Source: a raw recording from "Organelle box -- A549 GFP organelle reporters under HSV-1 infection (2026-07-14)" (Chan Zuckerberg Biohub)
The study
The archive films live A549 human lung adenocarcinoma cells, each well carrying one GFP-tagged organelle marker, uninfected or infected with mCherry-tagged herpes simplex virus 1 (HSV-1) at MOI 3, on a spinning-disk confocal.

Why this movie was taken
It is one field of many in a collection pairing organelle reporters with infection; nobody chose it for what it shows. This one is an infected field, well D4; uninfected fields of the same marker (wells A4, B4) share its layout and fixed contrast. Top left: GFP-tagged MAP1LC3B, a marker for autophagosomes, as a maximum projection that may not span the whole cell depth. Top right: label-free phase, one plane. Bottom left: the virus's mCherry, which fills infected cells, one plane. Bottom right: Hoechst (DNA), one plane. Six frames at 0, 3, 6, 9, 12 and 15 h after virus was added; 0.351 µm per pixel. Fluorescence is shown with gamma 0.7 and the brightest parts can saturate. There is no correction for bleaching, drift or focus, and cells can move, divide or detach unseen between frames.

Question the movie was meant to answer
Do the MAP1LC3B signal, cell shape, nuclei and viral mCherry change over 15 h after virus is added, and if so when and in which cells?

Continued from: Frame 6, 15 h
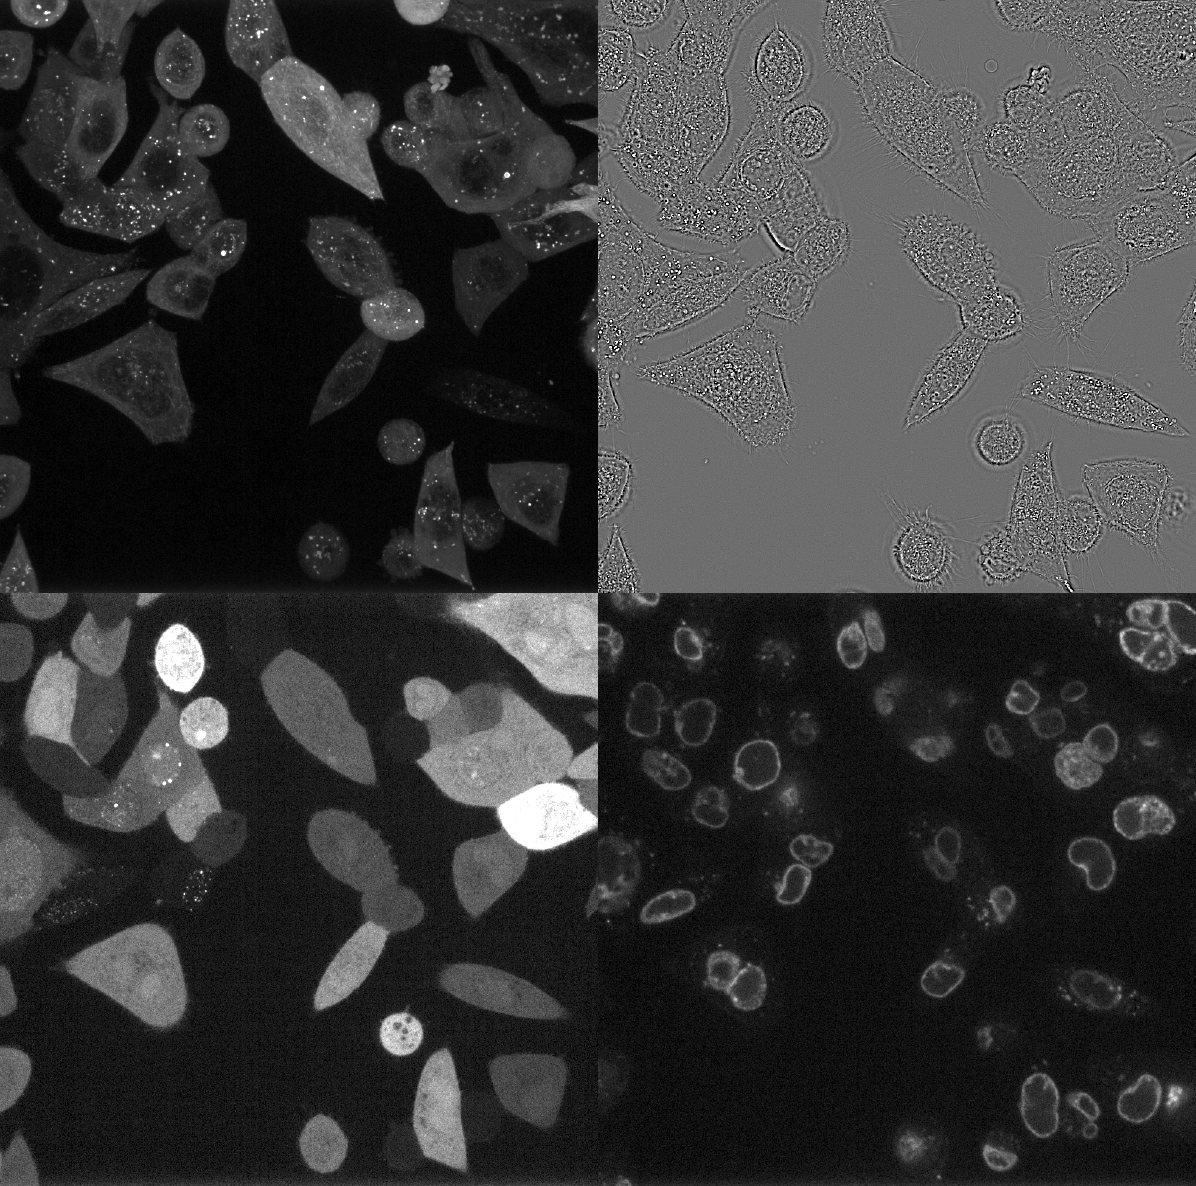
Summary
A549 cells form LC3B-coated autophagosomes while HSV-1 takes over their nuclei for gene expression and genome replication. Autophagosome load already varied between neighbours at 0 h, when nuclei were mostly smooth ovals. Until 3 h no cell showed mCherry, though cells were already retracting slightly and a few rounded. Between 3 and 6 h a minority switched on mCherry, and some nuclei became hollow, with DNA at the rim, consistent with replication compartments displacing chromatin. Many cells rounded by 6 h, mostly before detectable mCherry, and the sheet opened into clusters by 9 h. Several then respread as mCherry rose, so this rounding was partly reversible. Expression reached more than half of the cell area by 9 h and nearly all by 15 h, but levels differed widely, so infection progressed out of step. Cells probably merged in the upper centre by 12 h and in the left cluster by 15 h, while sharp mCherry steps elsewhere show that contact alone did not mix contents. LC3B puncta rose, fell or held steady in different cells. Most positive cells remained attached and kept their mCherry.

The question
Largely answered for mCherry, nuclei and shape. Viral mCherry goes from absent at 0 and 3 h to about a fifth of the cell area at 6 h, more than half at 9 h and nearly all by 15 h. DNA moves to the rim in some mCherry-positive nuclei at 6 h and in many by 9 to 15 h; three uninfected fields of the same marker show no comparable change. Cell-covered area shrinks from about 70% to 50%, and shrinks in two other infected fields, while uninfected fields fill in, so retraction belongs to the infected wells. It begins before mCherry, does not track it cell by cell and can reverse. LC3B is only partly answered. Bright puncta per cell area stay roughly level here and thin by half or more in uninfected fields, but the infected cells are also shrinking and thickening, and the total number falls, so this does not establish altered autophagy. Three-hour gaps blur cell identity.

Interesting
1. The upper-central cell loses half or more of its bright LC3B puncta between 12 and 15 h while mCherry triples. The virus may be shutting off autophagosome formation, clearance may have caught up, or a newly merged cell may be settling. The loss is clear, the cause is not. Bafilomycin, a tandem LC3 reporter and an ICP34.5 mutant would help separate these.

2. Two sites suggest cells mixing contents. In the upper centre, a bright and a dim cell become one outline whose LC3B equals their sum, though neither had visible mCherry beforehand. In the left cluster, mCherry and LC3B cross a former boundary at 15 h. Other touching cells stay distinct, so fusion may need particular glycoprotein levels or junctions. Moderate confidence, since overlap could mimic it. Membrane dye, z-stacks, minute-scale imaging and a gB or gH mutant would test it.

3. Some cells hold mCherry speckles, including a dim left-cluster cell from 6 h, brighter foci there from 9 h and two otherwise dim cells at 15 h. mCherry survives acid, so lysosomes may contain protein delivered by autophagy or engulfed from neighbours; aggregates are an alternative. Low confidence. LysoTracker, and co-culture with unlabelled uninfected cells, would test this.

